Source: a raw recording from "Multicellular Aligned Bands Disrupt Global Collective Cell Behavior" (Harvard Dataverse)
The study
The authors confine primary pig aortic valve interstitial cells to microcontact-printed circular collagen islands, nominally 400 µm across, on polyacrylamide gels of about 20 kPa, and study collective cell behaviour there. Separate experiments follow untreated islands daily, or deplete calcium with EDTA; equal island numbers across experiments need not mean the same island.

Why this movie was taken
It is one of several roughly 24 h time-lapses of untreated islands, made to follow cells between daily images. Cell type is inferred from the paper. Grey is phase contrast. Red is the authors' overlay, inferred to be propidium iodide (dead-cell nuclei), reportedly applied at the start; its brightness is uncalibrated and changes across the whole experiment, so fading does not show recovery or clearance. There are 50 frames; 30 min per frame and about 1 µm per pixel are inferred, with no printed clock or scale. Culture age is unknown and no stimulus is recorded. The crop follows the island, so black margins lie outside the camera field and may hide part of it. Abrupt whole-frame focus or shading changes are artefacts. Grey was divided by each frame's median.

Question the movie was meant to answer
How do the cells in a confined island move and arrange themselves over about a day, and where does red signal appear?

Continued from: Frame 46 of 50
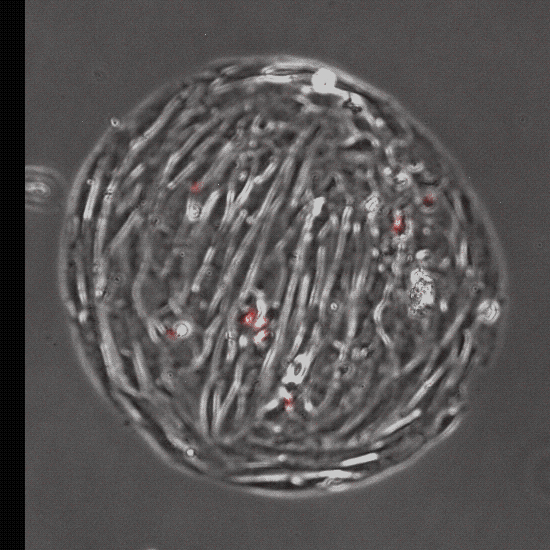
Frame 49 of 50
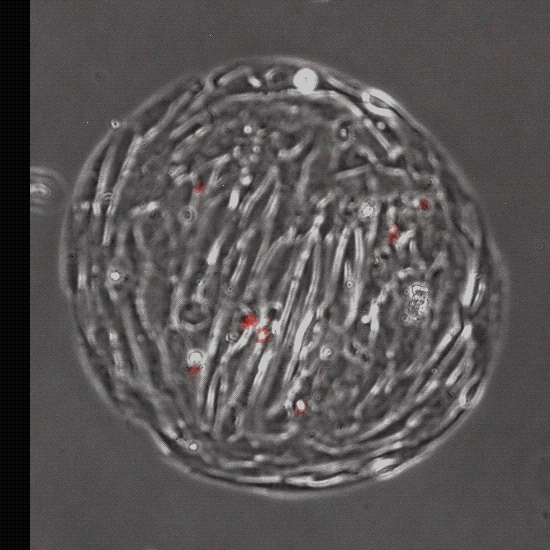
The layer keeps its axis, but its arch end is being rebuilt. The bright sphere on the rim there first seems to carry a tail, then looks like a lens with long arms along the edge, but within the last half-hour it is a smooth sphere again, above one long circumferential band. It has stayed round for about ten hours, far longer than the roundings that resolve here, so it is probably a loosely attached cell riding over that spindle, whose ends made the tail and arms; mitotic rounding is unlikely. Beneath it, axial cell tips pull back from the arch, and short oblique cells and a cluster of small, dye-free beads appear. The defect has probably become blunter and moved inward; the beads could be blebs or retraction fragments.

Near the convergence zone, a bright ring flattens into axial spindles within an hour, and a round flank cell spreads along the edge.

The propidium iodide nucleus on the flank travels about 40 µm toward the convergence end, with a round refractile body turning around it, so they may be attached. The central nuclei stay put and the others shift up to about 12 µm in mixed senses, so transport remains local. No new sites appear.

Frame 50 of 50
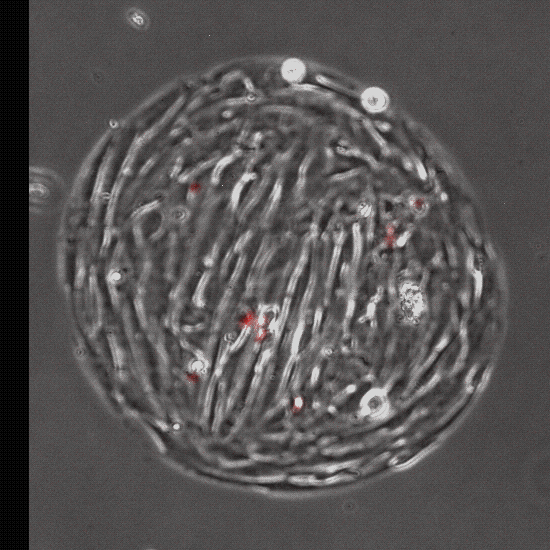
The interstitial cells end the recording still rounding within an aligned layer. Near the convergence zone, flattened cells give way within half an hour to a large, dye-free ring with short processes along neighbouring spindles. Mitotic rounding fits best, but filming stops before cleavage could show. The lens-shaped rim cell beside the arch also becomes a smooth sphere, while the existing sphere slips about 15 µm along and outward to the collagen edge, further support for weak attachment. Under the arch, the beads disappear and short, curved spindles occupy their place, favouring transient blebs or retraction fragments; the defect there stays blunt.

All eight propidium iodide sites persist. The flank nucleus and its refractile companion shift together, supporting attachment; the central nuclei stay put.

Over the day, the rim band and parallel core outlast repeated rounding, division-like events and local shuffling, without whole-island rotation. Five of the seven original dead nuclei first lay within about 65 µm of the convergence-end defect, but that defect then shifted away from the fixed central three. Their deaths predate filming, so this one island cannot show whether the defect mattered, and dye fading could have hidden new deaths.

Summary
Valve interstitial cells adhere to the collagen disc and crowd against its non-adhesive edge. From the start (0 h) this gives a circumferential rim band around a roughly parallel core, with spindles meeting in a comet-like defect near each end of the axis. Within this layout, cells repeatedly round and re-spread, usually within 0.5–1.5 h. Paired bodies that became spindles (7.5–8.5 h), and a tethered pair that separated (17.5–19 h), make division the best reading for several, although chromosomes were never seen. One smooth sphere instead stayed round near the collagen edge from 13.5 h to the end, so it was probably only loosely attached. The rim and core persisted to 24.5 h, with the core tilting by about 15°. The arch-end defect sharpened near the rim around 19 h, then became blunt and probably moved inward and toward one flank by 24 h. Seven dead nuclei were present at 0 h. They were undetectable at 10–12 h, returned in nearly the same layout at 12.5 h, and were joined by one rim site at about 16–16.5 h. Living neighbours probably carried the outer ones.

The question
The movie answers it partly. For arrangement it is clear: aligned core and rim band are visible in frames 1, 15, 24, 39 and 50, while individual cells turn over. For movement it is reasonably clear: outer dead nuclei move unevenly and in conflicting senses (frames 36, 46 and 49), so the island does not rotate as a whole, although single living cells cannot be followed for long. Propidium iodide marks three sites near the centre, two in the convergence zone and one on each flank (frame 1), later with a rim site (frames 33–50). Where death begins is not answered. Five of the seven first dead nuclei lay within about 65 µm of the convergence-end defect, but they predate filming and the defect later moved away from three of them. Fading (frames 21–25), which another island's movie shows at the same frames, could hide new deaths.

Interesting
1. Three central dead nuclei barely move for 24.5 h, while a convergence-zone nucleus probably travels to the flank (frames 20–39, part of it unseen while the dye had faded). The centre may flow little, or its dead cells may be trapped in matrix or between layers. Confidence is fairly high for the contrast and low for the cause. Confocal stacks, with tracking of labelled live nuclei and inert beads, would separate these.

2. Paired bodies often lie along neighbours or the rim (frames 16, 36, 41 and 46), although one pair lay across the axis (frame 22). Alignment and retraction fibres may orient division. Confidence is moderate. Histone and tubulin reporters would give spindle angles, to compare with local alignment before and after cutting the fibres by laser.

3. A ring-like rim body bearing propidium iodide elongated as if spreading, then left a small, compact body that kept the dye (frames 33–36). A living cell may have carried or engulfed dead material, or simply lain over it and moved off. Confidence is low. Membrane-labelled live cells mixed with pre-labelled dead ones, imaged in three dimensions with and without phagocytosis inhibitors, would test this.

